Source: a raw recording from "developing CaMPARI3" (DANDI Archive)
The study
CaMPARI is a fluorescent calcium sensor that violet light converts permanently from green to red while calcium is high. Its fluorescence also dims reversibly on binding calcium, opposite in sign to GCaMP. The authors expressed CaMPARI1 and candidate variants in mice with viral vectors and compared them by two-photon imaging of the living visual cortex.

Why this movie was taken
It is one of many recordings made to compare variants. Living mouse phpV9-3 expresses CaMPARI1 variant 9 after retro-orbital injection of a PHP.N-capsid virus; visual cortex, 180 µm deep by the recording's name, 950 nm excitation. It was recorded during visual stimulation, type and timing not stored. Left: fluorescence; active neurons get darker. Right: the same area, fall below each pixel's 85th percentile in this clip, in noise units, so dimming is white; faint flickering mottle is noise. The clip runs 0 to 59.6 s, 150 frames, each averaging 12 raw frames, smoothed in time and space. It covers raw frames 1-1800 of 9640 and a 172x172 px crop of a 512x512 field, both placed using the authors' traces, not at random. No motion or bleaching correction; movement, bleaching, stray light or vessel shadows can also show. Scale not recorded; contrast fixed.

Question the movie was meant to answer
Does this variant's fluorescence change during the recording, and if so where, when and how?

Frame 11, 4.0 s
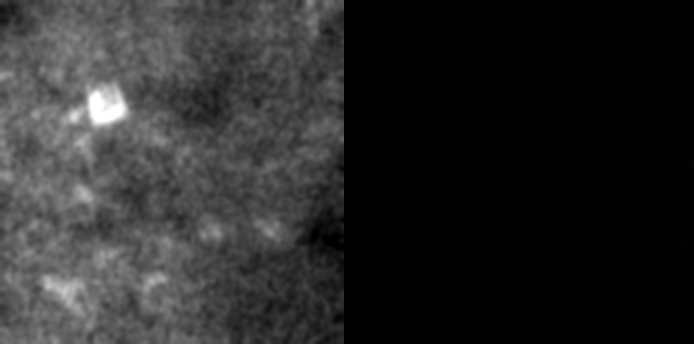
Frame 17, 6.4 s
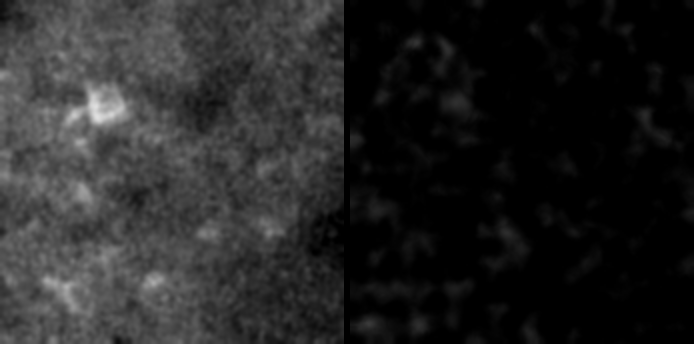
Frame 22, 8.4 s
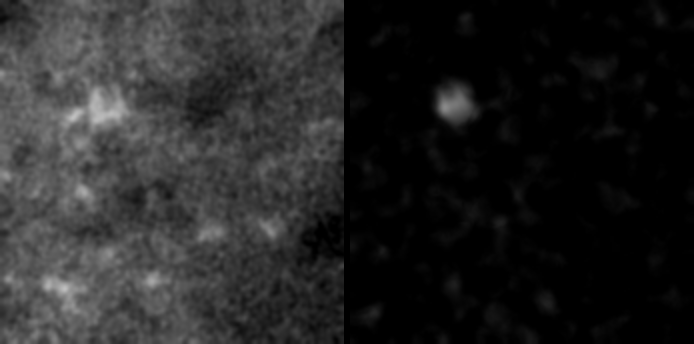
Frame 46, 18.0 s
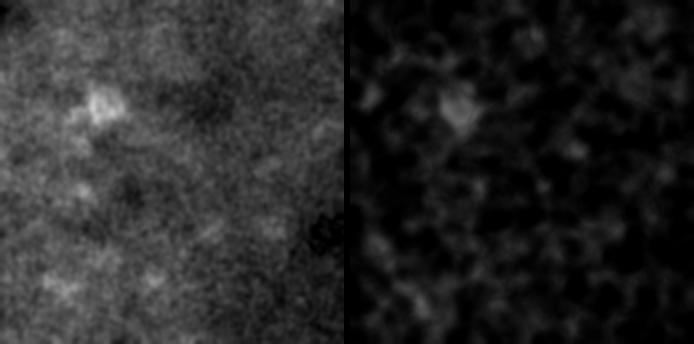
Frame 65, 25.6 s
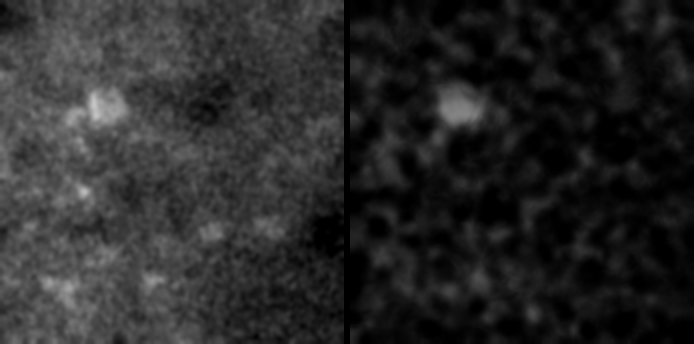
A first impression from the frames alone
Shared falls start about every 8 s, but only the bright cell stays dim for seconds afterwards. Seen: five field-wide falls start near 4.0, 12.4, 20.4, 28.4 and 36.0 s. Each is followed by a dimming patch confined to the soma, which outlasts much of the neuropil recovery (clearest at 8.4, 16.8 and 23.6 s). Known: CaMPARI dims on binding calcium and recovers on release. Inference: a timed input produces a broad component (shared activity, movement or light) plus a longer somatic calcium rise. This is the main evidence that variant 9 reports activity here.

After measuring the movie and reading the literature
Cell stays dim longer than tissue during stimulus
In one mouse whose brain cells carry a sensor that dims when calcium rises, the view darkened five times about 8 seconds apart, and each time one bright cell was still darker than its surroundings 3 to 4 seconds later, probably as part of a visual response.

What could not be tested comes first: there is no stimulus log, no calcium-insensitive label and no access to the other 7840 raw frames, so the cause of what follows is inferred.

Seen: the whole view of mouse phpV9-3 darkens near 4, 12, 20, 28 and 36 s but not at 44 or 52 s, five of seven cycles. A second recording of the same mouse at another depth, also starting at raw frame 1, has the same 8 s phase; V9-4, V9-6 and V8-5 do not, and V10-6 is marginal. The change is larger in brighter pixels, so it is not light added evenly, and lateral movement is at most 0.15 raw pixel.

About one second after each fall, soma and surroundings are both dim. At 2.8-4.0 s the soma is lower than the annulus after five of five falls, by 0.08 on average over seven cycles, and no control patch of the same size matches this. The soma's late-to-early ratio also exceeds that of all 150 patches. The other recording of this mouse shows the late excess in one cell, seven of seven cycles.

Against: 3 of 20 arbitrary cycle phases give a larger late difference in this clip, though none does in the other recording. The four cells measured in two other variant-9 mice do not show the pattern; one has a consistent but tiny difference of 0.006. The V10-6 cells depend mainly on two cycles. The surroundings stay about 12% down until 6 s, and the soma does not always outlast them beyond 5 s, so the reader's 'only the cell' is too strong. The clip was also chosen for its clearest dip; without the largest cycle the difference is 0.068.

The likely cause is a 4 s stimulus every 8 s: 9640 frames at 30 Hz make 40 such cycles, and PMC9871923, the nearest paper opened, used eight directions, five repeats, 4 s gratings and 4 or 8 s gray, and reported cells dimming during gratings. This would be an ordinary visual response in a variant under test.

Whether the soma adds its own response is open. The neuropil trace, slowed by 0.4-0.8 s and scaled up, explains 71-94% of the soma trace; a tail remains after that fit in five of five falls here, but is small in half of those in the other recording. Slow unbinding of CaMPARI1, coherent neuropil responses and blood-related shading could each contribute. The observation mostly holds for one cell here and one in a sister recording; the claim that variant 9 reports activity is plausible, not shown.

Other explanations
1. Soma is only a lagged, scaled copy of the neuropil (slow sensor or slower clearance). Neuropil low-passed with tau 0.4-0.8 s, gain 1.5-2.0, explains 71-88% (main) and 90-94% (other5) of soma variance. But after the best lag fit a tail remains in 5 of 5 falls (mean -0.087; 0 of 150 patches as low), and in other5 in 6 of 6, three of them -0.022 or smaller in size (mean -0.038; 0 of 150). 25% as whole cause of the tail; still a calcium signal.
2. Haemodynamic occlusion: gratings lower apparent GFP fluorescence in V1 (PMC12119086). May add to the shared fall; cannot be excluded without a GFP control. The 10-25% size and the tail local to the soma argue against it as the whole. 15% main cause of the shared part, 5% of the tail.
3. Axial movement: not excluded by small lateral shifts. The Y-shaped structure falls most early (-0.31) and then recovers, against a sustained shift. 8%.
4. Light leak or detector offset: should be equal in all pixels; the change scales with brightness. Below 2%.
5. Bleaching: cannot give repeated recovery; likely adds to the early decline. Below 2% for the cycles.
6. Selection: see tried_and_rejected.

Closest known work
Nearest, PMC9871923 (passages and a 12,000-character section of Methods and Results opened): CaMPARI1 and CaMPARI2 in mouse V1, 950 nm, 4 s drifting gratings then 4 or 8 s gray, 8 directions x 5; somata dim during gratings (median peak -0.105 for CaMPARI1); the Figure 4 caption says it shows example traces. Same: sensor family, assay, dimming in a 4 s window. Differs: AAV injected into V1, no variant 9. Left as new: only a soma-versus-neuropil time course in this variant, in 2 cells of one mouse; none was in the passages read.
PMC6202339 (passages): CaMPARI1 unbinds calcium slowly; bears on rival 1.
PMC5519560 (passages): grating-evoked neuropil in mouse V1 is strong, coherent and more reliable than somata, especially under anaesthesia; OGB/GCaMP6s.
PMC12119086 (passages): grating-evoked falls of GFP from haemodynamic occlusion; the control missing here.

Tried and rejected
Light leak as an additive offset. Lateral drift as sole cause. Universal 8 s rhythm across the dataset. Tail to 5-7 s in every cycle. Annulus regression alone explains 62% of soma variance after 12 s; residual sd 0.064 vs patch maximum 0.052.
Could processing make it? Averaging 12 frames and 0.4 s smoothing act equally on soma and annulus, and are too short for a 2.8-4 s difference. The right-hand panel's baseline was not used in the measurements. Cropping and excerpting placed the clip on the clearest dip, so size and patch ranks favour this cell; dropping the largest cycle leaves -0.068, but a random sample of cells was not possible. Out-of-focus light dilutes percentages; the gain-independent ratio still separates the soma. The dark level is an estimate (120-184 tried). Only contrast-scaled 8-bit clips were available, so the 40-cycle average and direction tuning were not testable.

